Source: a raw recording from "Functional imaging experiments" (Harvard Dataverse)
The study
27 tethered adult flies, each expressing GCaMP6s and tdTomato in one mushroom body output neuron type (MBON03, MBON04 or MBON22), were imaged in five 5-minute trials. Labels are inferred to mean single-housed, group-housed, or single-housed with no second fly introduced.

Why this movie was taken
It is epoch 1 of 5, the control trial, about 10 min after mounting, from a female inferred to be single-housed and never given a second fly. She is head-fixed on an air-supported ball; walking is not shown and there is no timed stimulus. Single-plane two-photon imaging shows MBON03 (MBON-beta'2mp) neurites in three panels of one field. Top, green: GCaMP6s (calcium). Middle: GCaMP6s dF/F, black (0 or less) through purple and orange to pale yellow (2.5 or more); F0 is each pixel's 20th percentile, with dim pixels damped. Bottom, magenta: tdTomato, a calcium-insensitive structural marker. 0.311 µm/pixel; orientation unknown. 300 frames, 1.00 s apart, each averaging 8 raw frames, aligned on tdTomato and smoothed; edges exposed by alignment are filled by reflection. Focal drift, deformation and bleaching are uncorrected, so changes shared with tdTomato may not be calcium. The authors excluded the first minute because the onset of scanning appeared to affect fluorescence.

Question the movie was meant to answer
What does baseline calcium activity in MBON03 neurites look like over five minutes in a fly that is alone?

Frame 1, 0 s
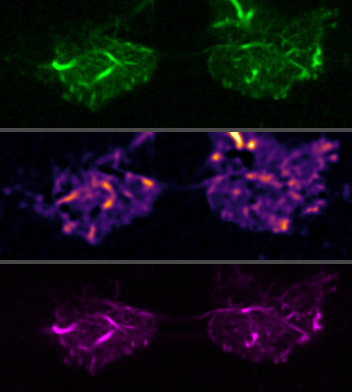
The paired mushroom bodies each feed an MBON03 (MBON-β'2mp), which collects acetylcholine release from many Kenyon cells. Each cell sends its dendrite across the midline into the opposite medial lobe and its main axon to the protocerebrum on that side (PMC4273437), so the two arbors belong to two different neurons. Other work shows that this output neuron is glutamatergic, that learning changes its odor drive, and that glutamatergic MBONs of this group influence avoidance and wakefulness (PMC4416108, PMC4273436). Calcium entering during activity raises GCaMP6s over seconds, while tdTomato reports only where neurite is. Here, with no second fly and no timed stimulus, the experiment asks what the neuron does by itself.

Two fine, probably largely dendritic meshworks contain thicker branches and edge swellings, and a faint neurite, probably one of the crossing trunks, spans the midline between them. Both start well above baseline, by roughly 60 to 80% in the fine mesh, with patchy dF/F and no single dominant hotspot within either. The strongest signal lies in a thick process beside one arbor, strong in GCaMP6s but almost absent in tdTomato. It may be calcium-loaded or a different neurite with unequal reporter expression; the zero-dF/F patch next to it suggests that a small shift in tissue position contributes. Because scanning has just begun, this general elevation could be a light-onset response or unbleached indicator rather than spontaneous firing.

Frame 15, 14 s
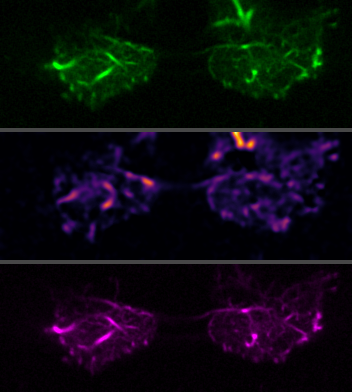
The two MBON03 arbors go through a shared calcium rise within two seconds of scan onset, then quiet down. GCaMP6s dF/F climbs across both meshworks by about 2 s, is already lower at 5 s and falls below its starting level by about 9 s. tdTomato shows no matching rise; it stays level until about 8 s and then loses 8 to 10% by 14 s. Bleaching or drift alone would not produce the rise, so part of the opening elevation was probably calcium, but they may add to the decline.

Because the rise is bilateral and spread through each arbor, it reflects common excitation rather than a local dendritic event. The same fly's four later trials open with the same fast rise and slow decay, so a response to the scanning light, direct or through Kenyon cell drive on both sides, is more likely than spontaneous activity. The decline probably combines fading drive with slow GCaMP6s decay and some bleaching.

The curved branch, the medial arbor tip and the thick process keep their relative hotspots throughout. That persistence suggests displacement from the tissue's later position, at least in part; at 7 s their contrast with neighbouring gaps sharpens while a midline strand brightens in tdTomato, pointing to slight movement or focal change.

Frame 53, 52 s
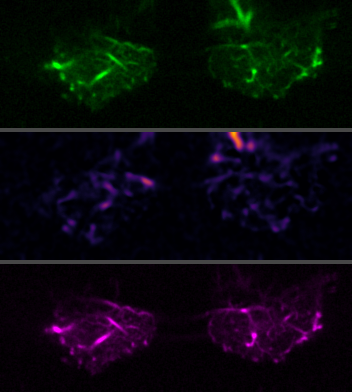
The two MBON03 arbors keep settling toward their low-calcium baseline, but not in a single smooth decline. GCaMP6s dF/F is higher across both meshworks at 20 s and lower by 27 s. It rises again from 30 to 36 s, weakens by 39 to 42 s, makes another shared rise at 47 to 49 s and is low again by 52 s. In the 30 to 36 s rise the arbor farther from the thick process leads and becomes the stronger, although it was the weaker one before, so drive to the two sides is not identical. Widespread fluctuations could reflect Kenyon cell or neuromodulatory drive waxing and waning, with falling excitation letting calcium be pumped out.

Movement accounts for part of this. At 20 and 46 s the hotspots and adjacent zero-dF/F gaps strengthen together, and near 30 to 34 s the tissue is visibly displaced, probably by the fly moving. By 52 s the midline neurite has faded in tdTomato too, so its GCaMP6s loss need not mean silence. The thick process still stands out after the arbors dim, which fits a separate neurite or a lasting displacement. All of this falls within the minute the authors excluded, so it is weak evidence for spontaneous activity.

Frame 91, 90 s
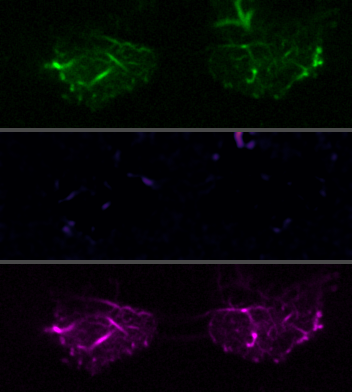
Both MBON03 arbors drop to a quiet, low-calcium state, probably because shared excitation falls and calcium is cleared; the GABAergic MBON-γ1pedc>α/β, which synapses on MBON03 dendrites in other work (PMC7909955), could also be holding them down. GCaMP6s dF/F is much weaker by 58 s, reaches its floor at about 65 s and is nearly absent at 77 to 84 s, while tdTomato shows both meshworks still in view.

Near-zero dF/F means near each pixel's 20th percentile, so most of the recording should lie at or above this level. Steady bleaching alone would put the minimum later. The neurons may still fire at a low rate.

The tissue moves repeatedly during this quiet: tdTomato branches change abruptly at 74, 81, 84 and 89 s, among the largest shifts so far, yet the fine mesh stays at its floor. Neither a movement of this size nor the optical change it causes is therefore enough to produce a calcium bout. The faint hotspots at the medial tip and nearby branches come and go with these shifts, so they probably reflect displacement, not local calcium events. The thick process stays bright in GCaMP6s even when its dF/F is low, favouring a separate neurite with unequal reporter expression.

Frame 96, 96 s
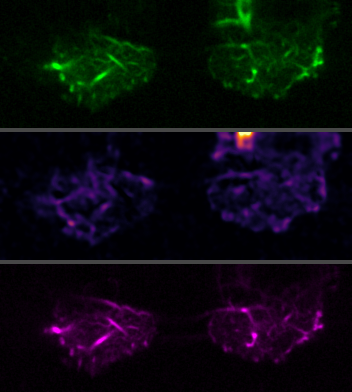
Both MBON03 arbors leave the quiet state in a shared calcium rise, the first clear candidate for spontaneous activity outside the excluded minute. They stay near baseline through 93 s, then GCaMP6s dF/F spreads across both meshworks in the next frame, by 95 s, and strengthens at 96 s. Fine-mesh GCaMP6s rises by roughly two thirds to over four fifths, while tdTomato regains only about a tenth after its dip at 93 s. The bilateral, fast onset fits common excitation, probably a burst of Kenyon cell input on both sides, and shows that the preceding low was not simply lost indicator.

At 93 s tdTomato blurs slightly and haze appears above the arbor beside the thick process, so tissue movement came just before the rise. The fly may have moved, and dopamine neurons supplying the mushroom body are active during walking in other work (PMC10168698), but walking is not shown here, and the larger shifts of the preceding 20 s brought no such rise. Displacement probably adds to the uneven hotspots and gaps, especially in the arbor farther from the thick process. That process also brightens in GCaMP6s, but its peak dF/F lies where the exposed edge appears filled by reflection, so its size is unreliable.

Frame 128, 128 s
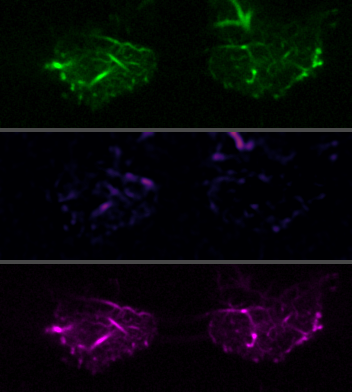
Both MBON03 arbors go through two calcium bouts of roughly 11 to 12 s and then return to quiet, so the 96 s rise was not a one-off. GCaMP6s dF/F peaks in both meshworks at 99 s. It then falls unequally: the arbor farther from the thick process is back near baseline by 106 to 107 s, while the one beside it stays raised and brightens again briefly at 110 s before fading by 112 s. Both rise together at 115 s, peak at 120 s, weaken by 123 s and are near baseline at 128 s. tdTomato varies by only a few percent. The shared onsets fit common excitation, but the lagging decline suggests that drive lasts longer on one side.

Tissue shifts accompany both bouts: branches move near 98 s, and at 115 s a shift coincides with the second onset. The fly may be moving as its MBONs become active, though focal change could contribute.

The thick process stays strong at 112 s, without obvious edge reflection, then dims by 128 s in a similar position. This suggests a calcium signal partly independent of the arbors, further favouring a separate neurite, although faint tdTomato there leaves focus unchecked.

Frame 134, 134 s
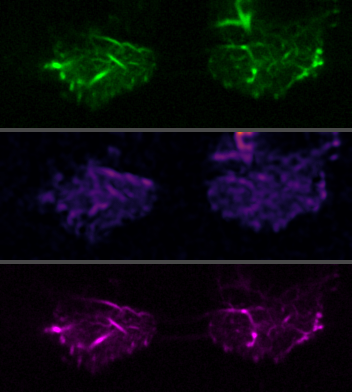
Both MBON03 arbors begin a third shared calcium bout after about four more quiet seconds, and this one is the hardest so far to explain by tissue movement. They stay near baseline through 131 s, most completely in the arbor beside the thick process. At 132 s the tissue jerks, distorting tdTomato and producing bright dF/F streaks along edges and branches that are mostly displacement. By 133 s the neurites are nearly back in place, yet GCaMP6s dF/F now fills both meshworks. It strengthens by 134 s, especially beside the thick process, without tdTomato brightening.

Such an even, bilateral rise fits common excitation spread through each arbor. As at 115 s, a shift comes with the onset, whereas comparable jerks between 74 and 89 s left the arbors quiet. The fly's movement may recruit Kenyon cell or neuromodulatory input only in some states, or one arousal signal may drive both; one-second sampling cannot tell.

The thick process and its side branch brighten too, so if it is a separate neurite it probably shares some of this drive.

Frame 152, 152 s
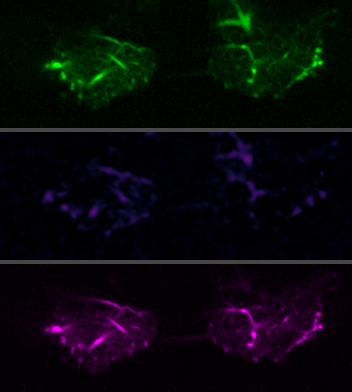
Both MBON03 arbors sustain their third calcium bout for nearly 20 s, then drop out of it quickly, so this lone fly's activity includes prolonged active periods as well as shorter bouts. The two sides peak at different times. The arbor beside the thick process is strongest at 137 to 140 s and sags by 143 s; the opposite arbor, weaker until then, reaches its own peak at 144 to 145 s, when it is at least as strong. GCaMP6s dF/F is still widespread in both at 149 s, and tdTomato varies by only a few percent. One impulse followed by slow indicator decay would not do this, so Kenyon cell or neuromodulatory drive was probably renewed, and favoured the other side. Near-baseline meshworks by 152 s suggest that drive stopped, or inhibition returned, and calcium was cleared within about three seconds.

The tissue shifts slightly at 144 s, which may exaggerate the switch. The forked branch and edge swellings stand out at 146 and 152 s; at 152 s tdTomato also shows the fork and midline neurite more clearly, indicating displacement. The thick process dims at 143 s, brightens at 149 s and fades with the arbors, consistent with partly shared drive.

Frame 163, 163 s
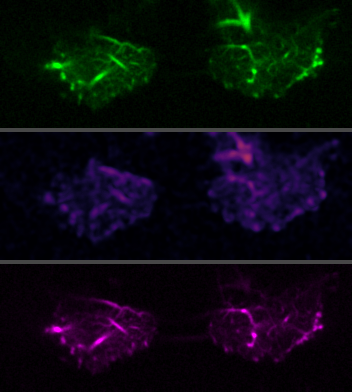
The two MBON03 arbors begin a fourth calcium bout, but this time they do not rise together. After both are near baseline at 154 s, GCaMP6s dF/F spreads across the arbor beside the thick process by 157 s. The opposite meshwork stays mostly quiet then, fills in only partly by 159 s and becomes widespread by 161 s. Both remain active at 163 s, more strongly beside the thick process, without matching tdTomato brightening.

This stagger qualifies the earlier picture of purely common excitation: Kenyon cell or neuromodulatory input probably reaches the two sides with different strength or timing. A weaker drive could look delayed because GCaMP6s responds slowly, and slight tilt of the tissue could also dim one side.

Displacement again comes first. At 156 s the fork, edge swellings and thick process light up as hotspots with little signal between them, and they sharpen again at 159 s. The thick process stays bright at 161 and 163 s, so it probably shares the drive.

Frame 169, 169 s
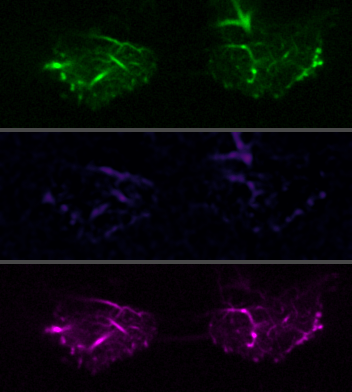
The fourth calcium bout ends in both MBON03 arbors together, although it began with a stagger. GCaMP6s dF/F strengthens at 164 s, most clearly beside the thick process, then declines from 165 s. The fine meshworks are weak by 167 s and near baseline by 168 to 169 s, while tdTomato stays broadly steady. A shared offset suggests that Kenyon cell or neuromodulatory drive to both sides stopped at about the same time, letting calcium be pumped out over a few seconds. The whole bout lasts about eleven seconds, like the first two and little more than half as long as the third.

The fork, thicker branches and edge swellings outlast the meshwork. Wider neurites have less membrane per volume and may clear calcium more slowly, but some swellings and branches sharpen at 167 s while the mesh fades, favouring displacement or focal change for part of this. The thick process dims yet stays above its baseline, again only partly following the arbors.

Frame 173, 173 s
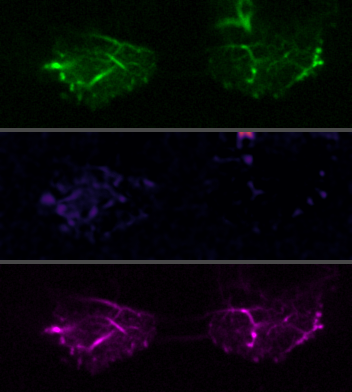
Both MBON03 arbors stay in the quiet state after the fourth bout, then the arbor farther from the thick process alone shows a weak rise. Through 172 s the fine meshworks remain near baseline, with residual dF/F confined mainly to thicker branches and edge swellings. These hotspots change from second to second, so small displacements probably contribute more than slow calcium clearance, which would give a steady fade.

At 173 s faint GCaMP6s dF/F spreads through much of the far meshwork, strongest toward its outer side, while the other stays close to baseline. This reverses the fourth bout's asymmetry and, if it is calcium, suggests that Kenyon cell or neuromodulatory input can favour either side. One frame cannot establish that: tdTomato shows the far arbor's branches changing outline and a second faint midline strand appearing, so tissue shift or focal change may explain part or all of it.

The thick process dims by 172 s; its bright end at 173 s coincides with edge reflection and is not evidence of activation.

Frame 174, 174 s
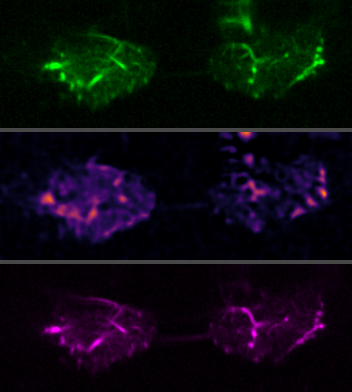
The MBON03 arbor farther from the thick process enters a fifth calcium bout, so its faint rise at 173 s was probably the start of real excitation and not only tissue shift. GCaMP6s dF/F now fills that whole meshwork, including fine neurites between the branches, rising by over 40% in one second while its tdTomato gains only about 7%. The opposite arbor rises slightly less and more patchily, reversing the fourth bout's order. Kenyon cell or neuromodulatory drive therefore probably does not always favour one hemisphere, although a tilt of the tissue could mute one side.

Displacement again accompanies the onset. In the arbor beside the thick process, the fork and edge swellings light up next to zero-dF/F gaps, and the midline neurite thickens in tdTomato, so its faint GCaMP6s gain need not be calcium. The hotspots in the leading arbor are probably partly displacement too. The thick process is smeared by edge reflection, so whether it joins this bout cannot be judged.

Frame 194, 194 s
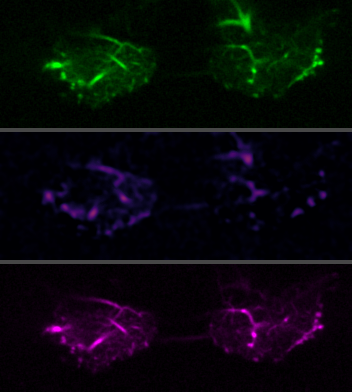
The MBON03 arbors complete the fifth calcium bout and run through a sixth, with the stronger side switching between them. At 177 s the edge swellings and zero-dF/F gaps have largely subsided, so much of their contrast at 174 s was displacement. GCaMP6s dF/F nevertheless still fills the meshwork farther from the thick process and is weaker in the other, although tdTomato shows both clearly. This makes tilt a less likely cause of the asymmetry and supports Kenyon cell or neuromodulatory drive of unequal strength on the two sides.

Both remain active at 181 s and weaken by 184 s, the far arbor less completely. By 187 s both fill again, now more strongly beside the thick process, and they stay active at 191 s. Near-baseline fine mesh by 194 s suggests that drive stopped and calcium was cleared within about three seconds. The residual fork and swellings probably reflect displacement.

The thick process dims at 184 s, brightens by 191 s and outlasts the mesh, again fitting partly shared drive.

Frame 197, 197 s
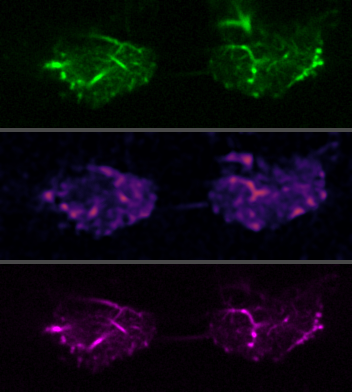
Both MBON03 arbors enter a seventh shared calcium bout after only a brief pause. GCaMP6s dF/F in the fine meshworks stays near baseline through 195 s. It begins to return in patches at 196 s and fills both arbors at 197 s, somewhat more strongly beside the thick process, while tdTomato stays level or slightly dimmer. The fast bilateral onset fits renewed common Kenyon cell or neuromodulatory drive.

No obvious jerk precedes this rise. The tdTomato branches keep their outline, although smearing at the outer end of the thick process at 196 to 197 s suggests a small shift. A large movement therefore seems unnecessary for a bout. The fork and edge swellings were already hotspots before the mesh filled, so calcium is probably adding to a lasting displacement there.

The thick process's junction changes little as the arbors rise, again suggesting partial independence. The midline neurite fades at 195 s and returns at 196 s in tdTomato too, so its flicker is probably focal.

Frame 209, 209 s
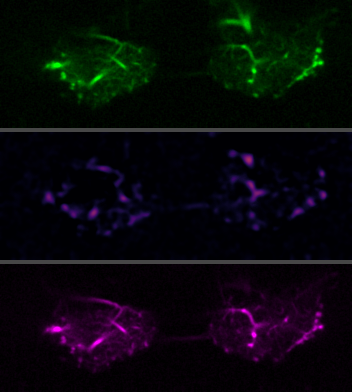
Both MBON03 arbors sustain the seventh calcium bout for about ten seconds, then leave it together. GCaMP6s dF/F still fills both meshworks at 205 s, becomes patchy by 207 s and is near baseline by 209 s, while tdTomato stays broadly steady. This fits Kenyon cell or neuromodulatory drive stopping on both sides, followed by calcium clearance. The arbor beside the thick process is stronger from 199 to 205 s, so drive is probably unequal again, though the offset is shared.

At 198 to 199 s the tissue shifts: the fork and edge swellings sharpen while gaps open in the mesh. Because this follows the onset, it cannot have started the bout. Between 205 and 209 s the fork loses about a third of its GCaMP6s but only about an eighth of its tdTomato, so its hotspot was not displacement alone; a shifted branch over low-F0 pixels probably exaggerates real calcium changes.

The thick process peaks near 204 s and dims with the arbors, supporting shared drive more than its junction did at 197 s. The midline neurite also weakens by 209 s, but its tdTomato falls by about a fifth, so much of that loss is focal.

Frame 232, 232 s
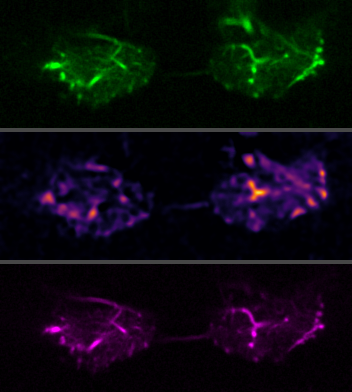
Both MBON03 arbors pass through an eighth calcium bout, go quiet, and are in a ninth by 232 s, so the lone fly keeps alternating between active and quiet states. A small rise at 210 to 212 s first appears almost only beside the thick process. GCaMP6s dF/F then spreads from 216 s, again mainly on that side, fills both meshworks more evenly at 221 s, is near baseline in the fine mesh by 224 s, and returns from 229 s to be widespread at 232 s. tdTomato rises by only a few percent with each bout. This fits recurring Kenyon cell or neuromodulatory drive, again probably stronger beside the thick process.

Both bouts start with tissue movement. Branches shift at 216 s, and at 228 s the whole field jumps for a single second and returns, after which calcium climbs within two seconds. The fly's movement and its MBON drive may share a cause.

The fork and edge swellings are muted at 221 s despite active mesh, stand out at 224 s over quiet mesh, and vanish during the 228 s jump. Tissue position therefore sets much of their contrast, with calcium adding to it.

A diagonal band between the thick process and edge swellings appears in GCaMP6s at 217 and 232 s but barely in tdTomato. It brightens with the bouts and is less distinct at 221 s, suggesting a GCaMP6s-rich neurite, perhaps related to the thick process, that is active with the arbor and shifts in focus.

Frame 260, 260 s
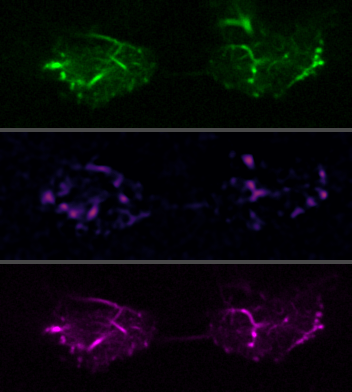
The MBON03 arbors stay in one long, uneven active period, the longest so far at about 27 s since 229 s, before both go quiet by 256 to 260 s. Beside the thick process GCaMP6s dF/F peaks at 236 s, dips at 239 to 240 s, rises again at 242 s, sags at 246 to 247 s and fills the fine mesh once more at 249 to 251 s. None of these dips reaches the quiet level. The opposite arbor changes less; it climbs while the other sags and briefly matches or exceeds it at 246 to 248 s. With tdTomato varying by only a few percent, this fits Kenyon cell or neuromodulatory drive renewed several times and shared unequally.

By 255 s the fine mesh has mostly faded on both sides, while the fork, thick process and midline neurite stay strong; by 260 s they have dimmed. The midline neurite also loses about two fifths of its tdTomato and the fork about a seventh, so a focal or positional change explains much of that late fading, and slower calcium clearance in thicker neurites need not.

The diagonal band is strong with the mesh at 251 s and is fading by 255 s with little tdTomato change, so focus alone is probably not the full explanation; it may share the arbor's drive.

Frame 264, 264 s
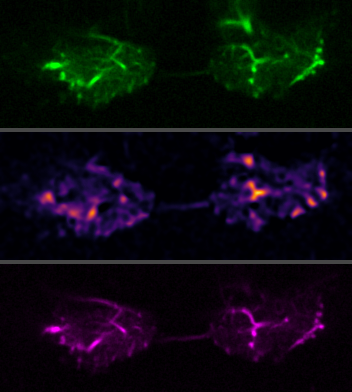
Both MBON03 arbors leave the quiet state in another shared calcium bout, so the alternation between active and quiet states continues late in the recording. The fine meshworks stay near baseline through 262 s. GCaMP6s dF/F then spreads faintly across both at 263 s and strengthens at 264 s, far more than the roughly 5% gain in tdTomato. The two sides rise together and to similar levels, which fits common Kenyon cell or neuromodulatory drive, without the strong bias toward one arbor seen in some earlier bouts.

The mesh rises first: at 263 s the fork, edge swellings and thick process have changed little, then the fork and swellings brighten sharply at 264 s. The tissue shifts in that same second: the fork gains about an eighth in tdTomato, the midline neurite brightens by more than half, and gaps deepen beside the branches. Displacement therefore probably accounts for much of that step, and the midline neurite's dF/F gain is ambiguous. No obvious jerk precedes the first rise at 263 s, again suggesting that a large movement is not required; the shift follows it.

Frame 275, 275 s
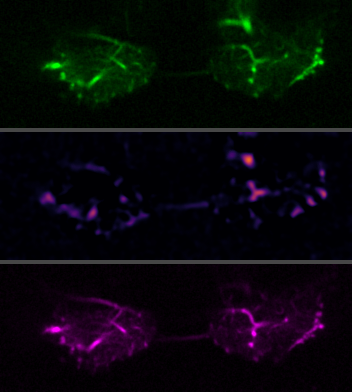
Both MBON03 arbors peak together and then leave this bout gradually. GCaMP6s dF/F is strongest across both meshworks at 266 s, declines through 268 and 269 s, is patchy by 271 s and is near baseline in most fine neurites by 275 s. tdTomato keeps nearly the same outline throughout, so this decline is mostly calcium. At about nine seconds it is slower than the roughly three-second drops near 152 and 194 s, so Kenyon cell or neuromodulatory drive probably tapered rather than stopping abruptly.

In the arbor farther from the thick process, the interior mesh empties before the lower rim and thicker branches. The fork in the other arbor also dims from its 266 s peak but outlasts the mesh, consistent with slower clearance in wider neurites added to a lasting displacement.

The diagonal band appears with the peak and is nearly gone by 273 s without a tdTomato change, strengthening the case that it shares this drive. The thick process instead stays bright at 273 s, again partly independent.

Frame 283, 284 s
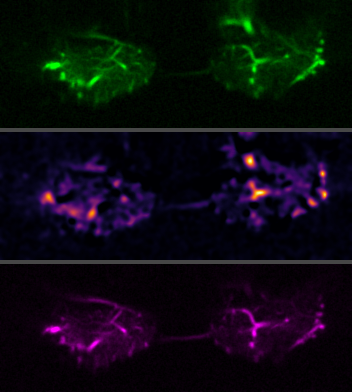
Both MBON03 arbors finish settling after the last bout, then enter another shared calcium bout. From 276 to 280 s the fine mesh keeps falling, reaching its lowest level since 95 s or close to it, and the fork dims by a similar fraction with only a small tdTomato loss. The similar decline gives no sign that thicker neurites clear calcium more slowly here; their fixed hotspot shapes still point to a lasting displacement.

Calcium returns in both arbors at 281 s, more strongly beside the thick process, and GCaMP6s dF/F fills much of both meshworks by 283 to 284 s. tdTomato rises too, but by less than a tenth. Renewed Kenyon cell or neuromodulatory drive to both sides probably explains this. No large jerk precedes the onset; the tissue shifts at 283 s, after calcium has begun to rise. Deep gaps beside the fork show that displacement still exaggerates the pattern.

The diagonal band returns with the mesh, again barely visible in tdTomato, further supporting shared drive. The thick process stays visible at 280 s over quiet mesh, then brightens more slowly than the arbors, so it remains only partly coupled to them.

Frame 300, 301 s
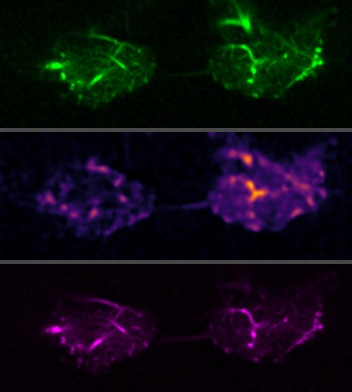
Both MBON03 arbors end a brief calcium bout and enter another, which becomes strongly one-sided as the recording ends. GCaMP6s dF/F in the fine mesh is near baseline by 287 s and stays there at 292 s. Both sides rise by 295 s; then the arbor beside the thick process keeps strengthening and is almost evenly filled by 301 s, while the opposite one becomes patchier. Since tdTomato shows both arbors without matching brightening, Kenyon cell or neuromodulatory drive probably became unequal after a shared start, although tilt could contribute.

The gaps fill in and the edge swellings weaken as the mesh strengthens, so displacement set much of their contrast. The fork stays bright in dF/F while its tdTomato dims, favouring real calcium there. The diagonal band and thick process rise again with this arbor.

This lone fly's baseline is therefore recurring bouts, lasting a few to over ten seconds and separated by quiet, not a steady level. Whether they track its movement remains unknown.

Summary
Each MBON03 collects acetylcholine input from many Kenyon cells through a dendrite in the medial lobe opposite its cell body (PMC4273437), so the two arbors are two neurons. Other work shows that MBON03 is glutamatergic and that learning changes its drive (PMC4416108). In this lone fly, both arbors alternate between quiet, low-calcium periods and active bouts. GCaMP6s rises within 2 s of scan onset and settles unevenly to a floor from about 65 to 93 s; the same fly's later trials open with the same rise and decay, so this probably reflects scanning. From 95 s, bouts recur: some last about 11 to 12 s (95 to 107 s, 115 to 126 s, 157 to 168 s), others are shorter (281 to 287 s) or much longer (132 to 151 s, and 229 to 256 s with dips). The last is still under way at 301 s. Calcium usually spreads through both arbors while tdTomato rises only about a tenth as much, so shared Kenyon cell or neuromodulatory drive is the likely cause. Quiet returns over about three to nine seconds, as drive stops or tapers, or inhibition returns, and calcium is cleared. Strength is often unequal, favouring the arbor beside the thick process at 157 and 301 s and the other at 174 s.

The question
The movie answers this partly. After the excluded first minute, MBON03 baseline is not a steady level: quiet at 84, 128 and 260 s alternates with about a dozen bouts, seen at 99, 137 to 149, 197 and 265 s, for example. The same fly's four later trials show similar recurring bouts. They are usually bilateral but can be one-sided, as at 157 and 301 s. Timing is more trustworthy than amplitude. tdTomato fades by about a third from start to end, and the imaged plane drifts, mostly between about 125 and 200 s, bringing the fork and midline neurite into view; many fixed dF/F hotspots are probably exaggerated by this. One fly without walking data or a comparison condition cannot show that this pattern is typical, movement-independent or caused by isolation.

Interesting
1. The stronger side switches between bouts (157, 174, 187 s) and within one (139, 145 s). Dopamine neurons mostly innervate both hemispheres (PMC4273437), so the difference may come from Kenyon cells or inhibition on each side, perhaps linked to turning. Confidence is moderate, because tilt could mimic it. Volumetric imaging of both arbors with ball tracking would test this.

2. The thick process and diagonal band are strong in GCaMP6s but faint in tdTomato. The thick process only partly follows the arbors (112, 273 s), whereas the band rises and falls closely with the mesh beside it. In one MBON03 driver, reporters at different genomic sites label different sets of neighbouring MBONs (PMC4273437), so they may belong to another neuron, if a similar driver was used here. I am fairly confident of the mismatch, less of its cause. Single-cell labelling, tracing from a high-resolution stack and swapped reporters would help.

3. Tissue shifts come with many onsets (115, 132, 156, 174, 216, 228 s) and follow others by a second or two (197, 263, 281 s), yet the jerks at 74 to 89 s brought no bout. Movement or arousal may go with MBON03 activity without being sufficient for it. Confidence is low at one-second sampling. Faster imaging with leg video, and silencing Kenyon cells or dopamine neurons, could separate movement, arousal and sensory drive.

